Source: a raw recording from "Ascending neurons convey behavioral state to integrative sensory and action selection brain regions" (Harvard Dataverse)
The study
The authors screen ascending neurons, which project from the Drosophila ventral nerve cord to the brain, by two-photon imaging of their axons while the tethered fly behaves on a ball, spontaneously or after puffs.

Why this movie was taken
The collection has one representative video for each of 50 driver lines; different lines label different neurons and are not controls for each other. Adult female, SS38624 split-Gal4 driving OpGCaMP6f (cyan, calcium) and tdTomato (red, activity-independent); whitish where both are bright. Top: side camera, fly facing right, scale unknown. Bottom: synchronized cross-section of axons in the neck connective, about 0.16 µm/pixel horizontally. White outlines and magenta numbers 0-3 are burned-in axon ROI marks and can hide signal. 30 frames/s, 0-9.97 s; the two-photon image updates only about 4.3 times/s. Brief CO2 puff from a needle in front of the fly at 1.7 s (±0.2 s). This is a compressed, noisy rendering, not dF/F, so small calcium changes may be invisible; black or warped margins are probably padding or motion correction. The window was picked automatically from the authors' fluorescence traces.

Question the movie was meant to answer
What does the fly do during the excerpt, and does fluorescence in the marked axons change in relation to its behavior or the puff?

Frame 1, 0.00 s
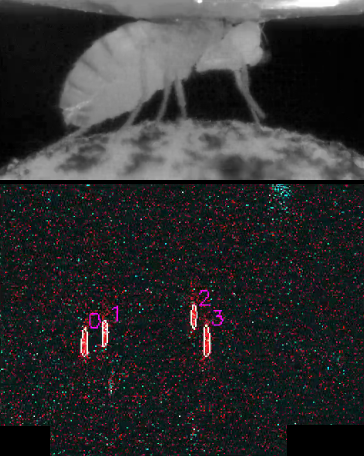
Ascending neurons carry reports from the leg and body circuits of the ventral nerve cord up through the neck connective to the brain, telling it what the body is doing or sensing. Here SS38624 labels four marked axons, cut in cross-section and arranged two on each side, which suggests two left-right pairs of neurons. Each axon holds tdTomato, which shows where it is whatever its activity, and OpGCaMP6f, which brightens when spikes open voltage-gated channels and calcium enters. A rise in OpGCaMP6f without a matching rise in tdTomato would therefore point to activity rather than movement of the tissue. The CO2 puff, due at about 1.7 s, may drive the fly to walk, groom or push, so the test is whether the axons follow the stimulus, the movement that follows it, or neither.

At the start the fly's visible legs are on or close to the ball, some reaching forward and some back, and its abdomen is curved down to near the surface. One frame cannot tell a pause from the middle of a step. All four axons are dominated by tdTomato with little OpGCaMP6f, consistent with low calcium. Weak signal outside the outlines, below axon 1 and at the dorsal or ventral edge of the section, is unassigned and cannot be read as activity of these neurons.

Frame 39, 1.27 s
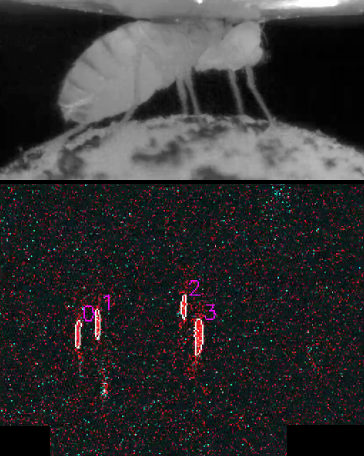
The fly is walking well before the puff is due, so its leg motor circuits are active without that stimulus. The forelegs lift and land quickly and repeatedly, raised forward at 0.70, 0.77, 0.83, 1.03 and 1.20 s with both lowered in between, so each swing lasts no more than about a tenth of a second. The ball's markings pass rearward, as in forward walking, and slow by about 0.9 s. They then run toward the head at about 1.0-1.17 s before turning rearward again, so the fly briefly steps backward and resumes. This small reversal comes at least 0.3 s before the puff can have arrived, which shows that the fly also reverses spontaneously.

The four axons stay dominated by tdTomato, and OpGCaMP6f inside them stays low and flat through forward steps and the short reversal. They shift together, as expected if the neck connective moves with the body, and small changes in their outlined size are not evidence of activity. Walking alone therefore produces no visible calcium response here. These neurons may report something other than ongoing stepping, or their walking signal may be steady or too small for this noisy rendering.

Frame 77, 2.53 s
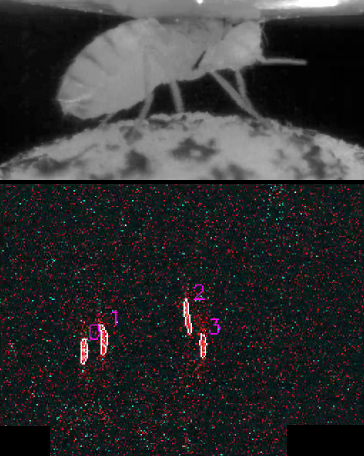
The fly snaps from forward to backward walking at the time of the puff. The ball's markings still pass rearward up to 1.77 s, reverse within about one video frame at 1.80 s, and after a brief check run toward the head through 2.53 s. The leg circuits have probably switched from pulling to pushing the body backward, with a foreleg repeatedly swung straight ahead between stances. In other flies, moonwalker descending neurons become active before this kind of ball rotation (PMC6197219), so a similar brain command may act here. The timing fits a response to air motion or odour from the front, but the uncertain puff onset, a single trial and the short spontaneous reversal at 1.0 s mean that chance cannot be excluded.

The four axons stay dominated by tdTomato through the puff and the first half second of backing, so neither produces a prompt, shared OpGCaMP6f rise. Only axon 0 looks clearly brighter in the image at 2.47 s, above anything it showed while walking; one image does not establish a response. Their shifting positions fit neck tissue moving during backing. The flickering signal at the section's edge remains unassigned.

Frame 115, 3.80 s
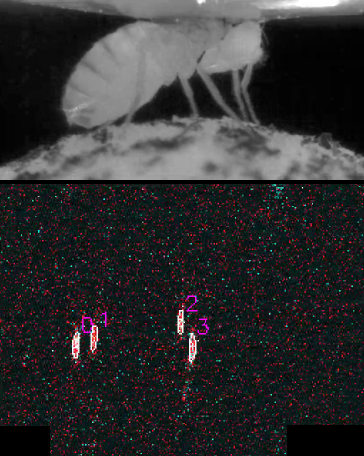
The fly stops backing and, soon after, all four ascending axons take in calcium, the main neural event so far. The ball slows around 2.6 s, speeds up again near 2.9 s and stops by about 3.04 s, so the retreat lasts about 1.2 s. The legs make their last placements by about 3.2 s, and the leg circuits then hold a posture.

OpGCaMP6f inside the axons is still near its walking level at 2.70-2.94 s, except in axon 0, which stays somewhat brighter. By 3.40 s axons 0 and 3 are about two and a half to three times brighter than during walking and axon 2 about twice. Axon 1 lags and is only moderately brighter at 3.64 s. tdTomato shows no matching rise, and axons 2 and 3 are no larger in section than during walking, so entry into the imaging plane does not explain it; spiking that admits calcium fits best. The rise begins about 1.7 s after the puff but within about 0.4 s of the ball stopping, so it follows the halt more closely than the stimulus. A signal of stopping, of standing posture or leg load, or a delayed effect of the puff could each produce it.

A patch at the section's edge shows stronger OpGCaMP6f signal around 3.17-3.37 s, then fades. It lies outside the marked axons and does not follow their rise.

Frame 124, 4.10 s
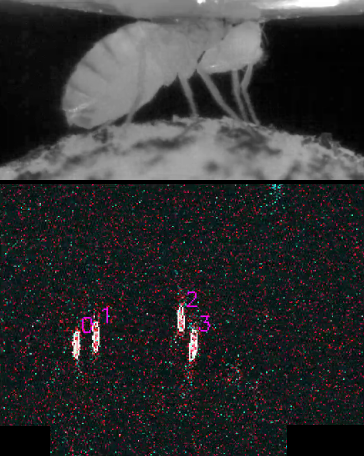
The ascending axons reach their strongest calcium signal while the fly stands. OpGCaMP6f inside all four is now about two to three and a half times its walking level, highest in axons 0 and 3 and lowest in axon 1, which has caught up by 3.87 s. The increase holds in both new two-photon images without a matching gain in tdTomato, and it is much larger than anything the outlines or noise produced during walking. The neurons on both sides are therefore probably firing together, more than two seconds after the puff and about one second after the fly stopped.

The leg circuits hold one posture, with every visible leg planted, and neither walking nor a second retreat has resumed. The ball only begins to creep toward the head, far more slowly than in any step. Some ascending neurons in other flies drive halting, suppressing walking commands and stiffening stance legs (PMC11446846). Whether SS38624 neurons help hold the stop or merely report it cannot be read from this timing. Faint mixed signal below axon 3 and off to its side remains unassigned.

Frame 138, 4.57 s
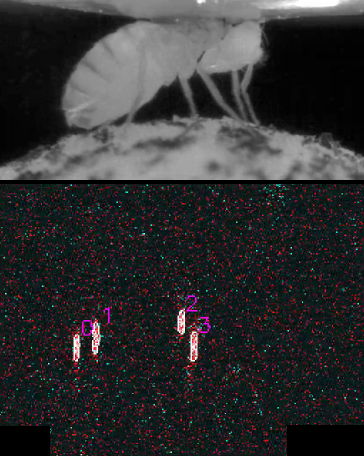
The ascending axons keep their raised calcium as the fly goes on standing. OpGCaMP6f inside all four stays at about two and a half times its walking level in both new two-photon images. Axon 0 dips at 4.34 s and recovers at 4.57 s, while axon 1, the slowest to rise, is now as bright as the others. tdTomato is still visible inside the outlines, but it has not grown to match. Even the slower indicator GCaMP6s loses half its signal in about a second in fly nerve cord recordings (PMC6197219), so a plateau lasting more than a second points to continued firing rather than one brief burst.

The leg circuits probably supply steady support rather than a stepping rhythm. Every visible leg stays planted and neither walking nor retreat has resumed. The ball creeps slightly toward the head, as if the standing legs push gently or settle, so the stillness is not quite complete.

OpGCaMP6f signal at the section's edge strengthens around 4.33-4.50 s, then fades by 4.57 s without a step. With only two new two-photon images and slightly shifting axons, tissue moving into view could explain it as readily as activity.

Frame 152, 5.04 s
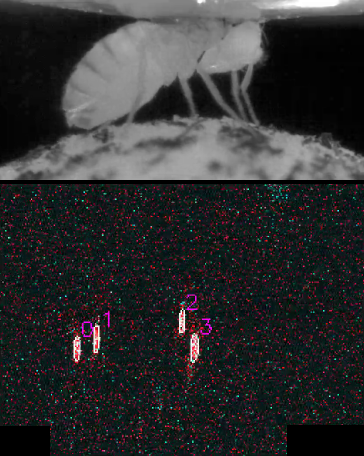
The ascending axons still carry raised calcium, although it is starting to ease. OpGCaMP6f inside them averages a little over twice its walking level in both new two-photon images, and axon 1 falls back first at 5.04 s. tdTomato remains visible but unchanged. Nearly two seconds after the retreat ended, the signal still accompanies quiet standing, which keeps a report of the halted posture plausible, but a slowly fading effect of the puff or retreat would look the same.

The leg circuits hold the same posture and no leg steps. The ball continues its very slow creep toward the head, so the planted legs may be pushing weakly or relaxing under load. Axon 1 moves slightly relative to its neighbours, which probably reflects small neck movements, imperfect motion correction or redrawn outlines. A faint tail below axon 3 is mostly tdTomato at 5.04 s, so it is better explained by labelled tissue in the plane than by activity.

The OpGCaMP6f patch at the section's edge stays weak with little change from 4.57 to 5.04 s.

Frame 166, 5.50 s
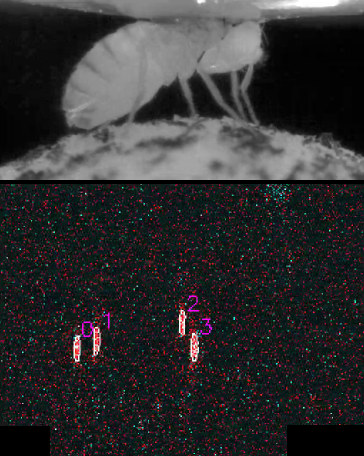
Calcium in the ascending axons declines gradually while the fly stands. OpGCaMP6f inside them averages about twice its walking level at 5.27 s and slightly less at 5.50 s, with axon 3 staying the brightest. The four axons are therefore not back at rest, and standing looks different from walking and retreat in this movie. Because the standing posture hardly changes while the signal falls, these neurons do not simply encode posture at a fixed level; their drive may adapt, or it may belong to the aftermath of the stop or puff.

The leg circuits hold the posture without producing steps almost four seconds after the puff was due. Only the ball's slow creep toward the head continues. Axon 3's outline lengthens at 5.27 s and shortens again by 5.50 s without much calcium change, so redrawing or slight tissue movement explains it better than activity.

The OpGCaMP6f patch at the section's edge weakens at 5.27 s and returns at 5.50 s without a step. Noise, tissue crossing the imaging plane or activity in unmarked tissue could each produce this.

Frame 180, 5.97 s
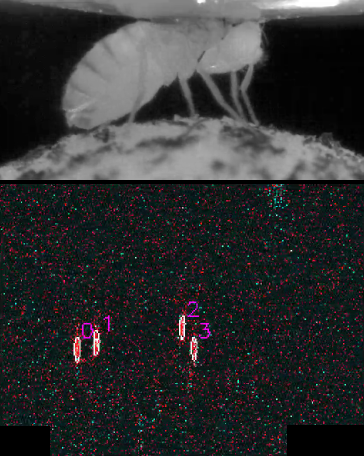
The ascending axons are still above their walking calcium level at 5.74 s, then drop sharply in the last two-photon image. At 5.74 s OpGCaMP6f fills axon 3 to about three times its walking level, while axons 0-2 stay more modestly raised. At 5.97 s axons 0, 2 and 3 fall close to their walking range together, and axon 1 does not. A shared pause in firing could do this. However, axon 2 also shifts and axon 3 shrinks in that image, its tdTomato area included, so part of the fall may come from the axons moving partly out of the plane.

The fly keeps standing, its leg circuits holding the posture without stepping. The slow creep of the ball toward the head goes on unchanged, so no visible movement accompanies either axon 3's peak or the drop.

The unassigned OpGCaMP6f patch at the section's edge weakens and returns again, still without a step.

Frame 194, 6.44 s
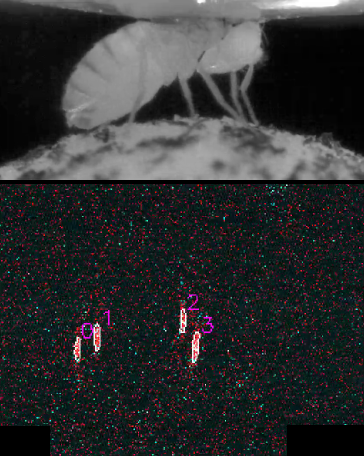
Calcium in the ascending axons recovers from the drop seen at 5.97 s. OpGCaMP6f inside all four averages nearly twice its walking level in both new two-photon images, with axon 3 again the brightest, so the drop was brief. Its quick reversal fits either a short pause in firing or the slight change of imaging plane in that image, since axons 1-3 have now shifted back toward the section's edge. With the legs still, this shift probably reflects small neck-tissue movement or imperfect motion correction.

The fly keeps standing, its leg circuits holding the posture it took up after the retreat. Every visible leg stays planted almost five seconds after the puff was due, and the ball's creep toward the head is now slowing.

The unassigned OpGCaMP6f patch at the section's edge is faint at 6.44 s. Because the axons also lie nearer that edge, tissue leaving the imaged area could explain the loss as well as falling calcium.

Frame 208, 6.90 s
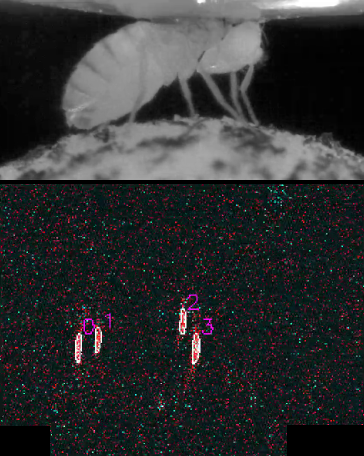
The ascending axons hold raised calcium as the fly stands. OpGCaMP6f inside them averages about twice its walking level at 6.67-6.90 s. Axons 0 and 3 are brightest, at more than twice their walking values, so the paleness of axon 0 belongs to a shared signal and is not only the outline. Axon 1 is the weakest and lies near its walking range by 6.90 s. The four axons therefore share a trend but differ in strength, as expected if the cells are driven together but not identically.

The leg circuits hold the posture without stepping, about five seconds after the puff was due. The ball's creep toward the head is almost over, yet the calcium signal does not fall with it, so the creep is unlikely to be its main cause.

The unassigned OpGCaMP6f patch at the section's edge returns by 6.67 s, just as axons 1-3 shift slightly back away from that edge. This modestly favours tissue moving in and out of the imaged area, although activity in unmarked tissue remains possible. A faint mixed-signal spot ventral or dorsal to the axons appears only at 6.90 s and cannot be assigned.

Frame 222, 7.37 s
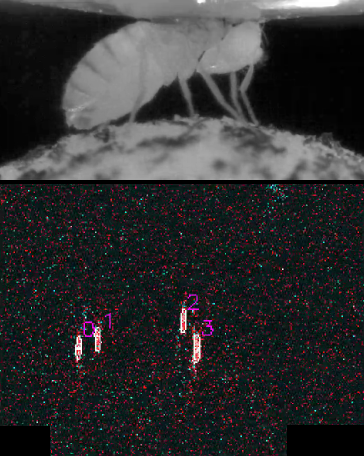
Calcium in the ascending axons rises modestly again while the fly stands. OpGCaMP6f inside them averages about twice its walking level from 7.14 s and nearly two and a half times at 7.37 s, when axons 0, 1 and 3 brighten together and axon 2, bright in the first image, falls back. Sparse OpGCaMP6f speckles just outside axons 0, 1 and 3 fit labelled membrane beyond the drawn outlines. The gain is smaller than the one that followed the halt, so it probably reflects a fluctuation in ongoing firing rather than a new event.

The leg circuits hold the posture without stepping, more than five seconds after the puff was due, and the ball has nearly stopped creeping. No movement or stimulus marks this second rise, so it is not a simple report of motion.

The unassigned OpGCaMP6f patch at the section's edge strengthens at 7.14 s as axon 2 shifts away from that edge, then weakens at 7.37 s as axon 2 shifts back. This again modestly favours tissue moving through the imaged area. The mixed-signal spot seen at 6.90 s is gone from its place by 7.14 s, so it remains unassigned.

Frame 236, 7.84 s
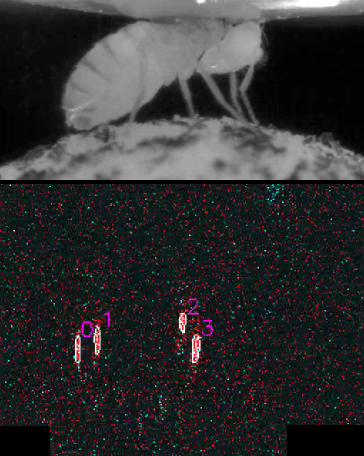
The second calcium rise in the ascending axons holds for one more image and then eases. At 7.61 s OpGCaMP6f inside them still averages more than twice its walking level, with axon 3 about three times and axon 0 about two and a half times. At 7.84 s axon 0 returns close to its walking level while axons 1-3 remain above theirs. Since the axons do not fall together, this looks like activity declining at different times in different cells, although a single noisy image per step limits that reading.

The fly keeps standing, its leg circuits holding the posture without stepping. Its visible legs, ball and curved abdomen hardly move, about six seconds after the puff was due, so the fading signal again has no visible motor counterpart.

The unassigned OpGCaMP6f patch weakens as axon 2 shifts away from that edge, then returns as axon 2 shifts back. This is opposite to the pairing at 7.14-7.37 s, so my case for tissue movement there now looks weaker. Small mixed-signal spots between and beyond the axon pairs do not stay in one place and cannot be assigned.

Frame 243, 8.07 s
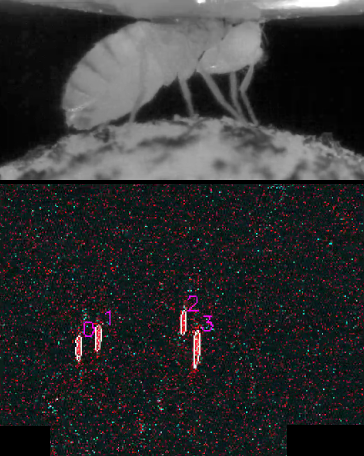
Calcium in the ascending axons falls to about its lowest level since the fly stopped. In the only new two-photon image, at 8.07 s, OpGCaMP6f inside all four drops together to little above its walking level, and tdTomato dominates each outline. Axon 2, the brightest with axon 3 just before, falls into its walking range. Axons 2 and 3 do not shift away from the plane, and their outlines are longer and narrower, so a real decline in firing is more likely than tissue movement. The posture is unchanged, so standing does not by itself keep these neurons active.

The fly keeps standing, its leg circuits holding the posture without stepping. Its visible legs, ball and curved abdomen do not move, more than six seconds after the puff was due.

The unassigned OpGCaMP6f patch shrinks to a faint trace along the section's edge, while the axons shift at most slightly toward it. Tissue partly leaving the imaged area could explain this, but given the inconsistent pairings, falling calcium in unmarked tissue or noise remains possible. The mixed-signal spot between axons 2 and 3 and the midline also disappears.

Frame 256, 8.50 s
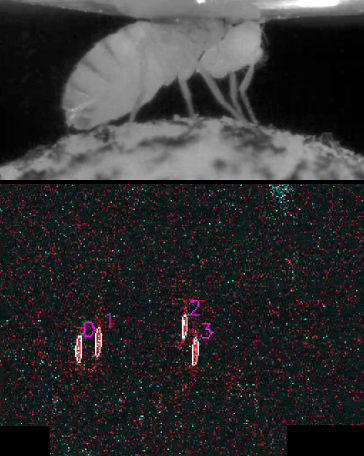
The ascending axons stay close to their low point, with OpGCaMP6f only modestly above its walking level. In the only new two-photon image, shown from about 8.3 s, axon 3 falls further, axon 0 gains a little, and axon 2 is mostly hidden by its narrow outline. The neurons are probably firing little, and the fly still does not step, so their quieting does not release walking.

The fly keeps standing, its leg circuits holding the posture. Its legs, ball and curved abdomen do not move, nearly seven seconds after the puff was due. Axon 3's outline shortens, and some tdTomato lies just outside axon 2's outline, so the outlines probably do not capture the whole axon, and their changes in size should not be read as activity.

The unassigned OpGCaMP6f patch returns strongly at the section's edge as axons 1 and 2 shift slightly away from that edge. Most such pairings now fit tissue moving into the imaged area, despite the contrary one around 7.60-7.84 s, but activity in unmarked tissue cannot be excluded. No leg movement accompanies its return.

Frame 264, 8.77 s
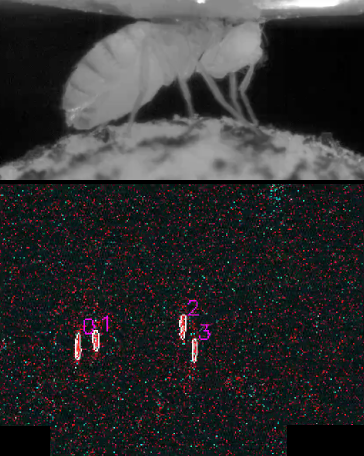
Calcium in the ascending axons stays moderately above its walking level. In the two new two-photon images, from 8.54 s and at 8.77 s, OpGCaMP6f averages about one and a half times that level, recovering slightly from the low point near 8.1 s. Axon 2 leads in the first image and the four are nearly equal in the second. Differences between single axons in one image are within the noise here, so only the shared, modest elevation should be trusted.

The fly keeps standing, its leg circuits holding the posture without stepping. Its visible legs, ball and curved abdomen do not move, about seven seconds after the puff was due. Axon 1's outline shortens without a matching OpGCaMP6f change.

The unassigned OpGCaMP6f patch weakens as axon 2 shifts toward that edge, but stays weak as axon 2 shifts back. My earlier reading that most such pairings favour moving tissue is therefore less secure, and noise or fading activity in unmarked tissue remains possible.

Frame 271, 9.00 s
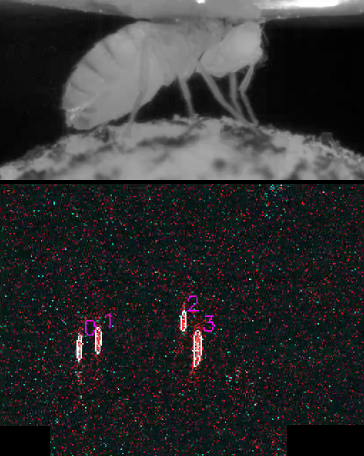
Calcium in the ascending axons edges up again while the fly stands. In the only new two-photon image, at 9.00 s, OpGCaMP6f averages nearly twice its walking level. Axon 0 rises most, to almost three times its walking value, and axon 3 to about twice, while axons 1 and 2 change little. Axon 0's outline is narrow, so its exact gain is uncertain, but its interior is brighter than the outline alone made it during walking. Axon 3 occupies a larger outline filled with tdTomato that extends into a tail, so more of the labelled axon probably lies in the imaging plane.

The fly keeps standing, its leg circuits holding the posture without stepping. Its visible legs, ball and curved abdomen do not move, more than seven seconds after the puff was due, so this gain has no visible motor or stimulus partner.

The unassigned OpGCaMP6f patch lies closer to the section's edge and looks slightly smaller as axons 2 and 3 shift that way, which fits tissue moving partly out of the imaged area. A faint mixed-signal spot beyond axon 3 cannot be assigned.

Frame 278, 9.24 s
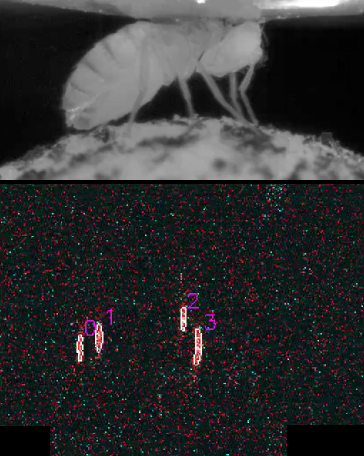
The ascending axons remain moderately elevated in calcium. In the only new two-photon image, at 9.24 s, axon 0 eases from its 9.00 s peak but stays about twice its walking level, and axon 2 rises to a similar degree. The mean across the four is unchanged. This does not look like one cell's isolated burst; low, fluctuating activity across the group, blurred by image noise, fits better.

The fly keeps standing, its leg circuits holding the posture without stepping. Its visible legs, ball and curved abdomen do not move, about seven and a half seconds after the puff was due. Axon 3 narrows and its tail fades, probably because slightly less of it lies in the imaging plane. A few OpGCaMP6f speckles beyond axon 2 are too isolated to assign.

The unassigned OpGCaMP6f patch spreads farther in from the section's edge although axons 1-3 shift slightly toward that edge. Simple movement out of the imaged area would shrink it, so my explanation at 9.00 s looks weaker; noise, uneven tissue movement or activity in unmarked tissue remain possible.

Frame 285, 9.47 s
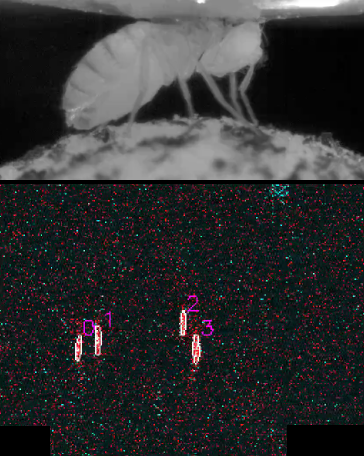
Calcium in the ascending axons holds steady at a moderate level. In the only new two-photon image, at 9.47 s, OpGCaMP6f is nearly equal across the four axons at a little under twice its walking level. tdTomato is visible in all of them, but the axons are still paler than when the fly walked. Axon 3's outline shortens without a large OpGCaMP6f change, which fits less of the axon in the plane or a redrawn outline better than a change in firing.

The fly keeps standing, its leg circuits holding the posture without stepping. Its visible legs, ball and curved abdomen do not move, nearly eight seconds after the puff was due. The isolated OpGCaMP6f speckles beyond axon 2 are gone, so they were probably noise.

The unassigned OpGCaMP6f patch becomes brighter and more compact at the section's edge as axons 1 and 2 shift slightly away from that edge. The brightening would fit tissue entering the imaged area, but such tissue should also reach farther in, and the patch does not. Movement alone therefore remains an incomplete explanation, with noise or activity in unmarked tissue still possible.

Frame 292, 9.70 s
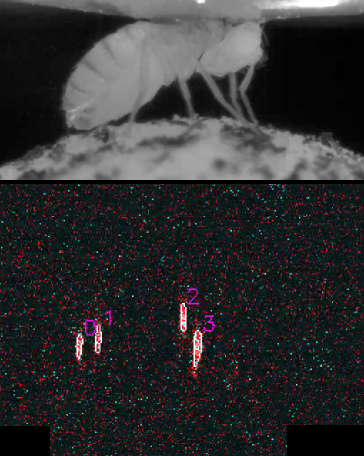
The ascending axons keep a moderate calcium signal. In the only new two-photon image, at 9.70 s, OpGCaMP6f averages about twice its walking level, slightly higher in axons 2 and 3. Axon 3's outline lengthens, with a tdTomato tail beyond it, so more of the labelled axon probably lies in the imaging plane, and part of its gain may come from that. Axons 0 and 1 are largely covered by narrow outlines, so their smaller increase is less certain.

The fly keeps standing, its leg circuits holding the posture without stepping. Its visible legs, ball and curved abdomen do not move, about eight seconds after the puff was due.

The unassigned OpGCaMP6f patch almost disappears as axons 2 and 3 shift toward that edge, while axons 0 and 1 hardly move. Uneven tissue movement out of the imaged area could explain the loss, but falling calcium in unmarked tissue remains possible. A faint mixed-signal spot beyond axon 3, similar to the one at 9.00 s, cannot be assigned.

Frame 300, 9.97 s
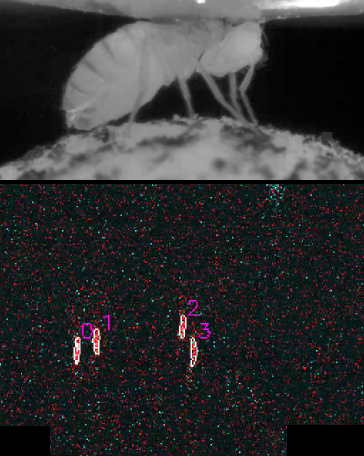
The fly ends the excerpt still standing, its leg circuits holding the posture without stepping. Its visible legs, ball and curved abdomen do not move, about eight seconds after the puff was due.

Calcium in the ascending axons is lower in the only new two-photon image, seen by 9.94 s. OpGCaMP6f falls toward the walking level in axons 1-3, while axon 0 stays about twice its own. Axons 2 and 3 shorten, axon 3's tail fades and less tdTomato shows, so part of this fall probably comes from less axon lying in the plane.

The unassigned OpGCaMP6f patch returns as the axons, especially axon 2, shift away from that edge. This fits tissue re-entering the imaged area, but activity in unmarked tissue remains possible.

Overall, OpGCaMP6f in all four axons was low while the fly walked forward and, except for a small early gain in axon 0, while it backed up. It rose together soon after the fly stopped, peaked near 3.9-4.1 s, and then declined unevenly. Activity linked to the halt and early standing fits best, but one puff and one stop cannot separate this from a delayed response to the puff.

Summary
Ascending neurons carry information from the ventral nerve cord's leg and body circuits to the brain. SS38624 marks four such axons in the neck connective, where tdTomato shows the axon and OpGCaMP6f brightens as spikes let calcium in. The fly walks forward from the first frames, steps backward briefly at about 1.0-1.17 s, and walks forward again until 1.77 s. At about 1.8 s, when the puff is due, the ball reverses within about one frame and the fly backs up until about 3.0 s. It places its legs for the last time by about 3.2 s and then stands until 9.97 s, while the ball creeps toward the head by about 3% of a body length and settles by about 7.5 s. OpGCaMP6f is low in all four axons during walking. Only axon 0 brightens slightly during the retreat. From 3.40 s, soon after the halt, the signal rises in axons 0, 2 and 3, and axon 1 follows by 3.87 s. At 3.87-4.10 s it is about two to three and a half times the walking level, without a matching tdTomato rise. It stays near two and a half times until about 4.6 s, declines, gains again around 6.7-7.6 s, falls near the walking level at 8.07 s and ends moderately raised.

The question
Largely yes. The fly walks forward with one short reversal (0-1.77 s), backs up (1.8-3.0 s), and stands (3.2-9.97 s). Fluorescence in the marked axons does change: a large, shared OpGCaMP6f rise follows the stop by up to about 0.4 s and the puff by about 1.7 s. Frames at 1.27 and 2.27 s show the low level, 3.97 and 4.10 s the peak, and 8.07 s the late low point. Neither forward walking nor the puff itself gives a prompt shared response. Activity tied to halting or early standing fits best, but the signal varies while posture hardly changes, so it is not a fixed posture code. One trial cannot exclude a delayed effect of the puff or retreat. The values are display brightness, not dF/F; outlines and noise limit single-axon, single-image readings, and some later dips coincide with axon shifts.

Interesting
1. The axons become active as the fly halts. Other ascending neurons drive halting by suppressing walking commands and stiffening stance legs (PMC11446846), while dorsal moonwalker ascending neurons report all-leg pushing (PMC6197219). SS38624 could resemble either; I am confident of the rise, not of its role. Aligning calcium to many spontaneous and puff-evoked stops, then activating and silencing the line, would test it.

2. The axons share the main rise, yet axon 0 brightens slightly during the retreat and axon 1 lags by one or two images. This could mean two cell types with different inputs, but the pattern rests on few images. Faster imaging over many halts, with each axon traced to its cell, would decide.

3. An OpGCaMP6f patch at the section's edge flickers without following the axons' calcium. During standing it tends to strengthen when the axons shift away from that edge, which modestly favours tissue crossing the imaged area over activity. A larger field with a calcium-insensitive GFP control would separate these.

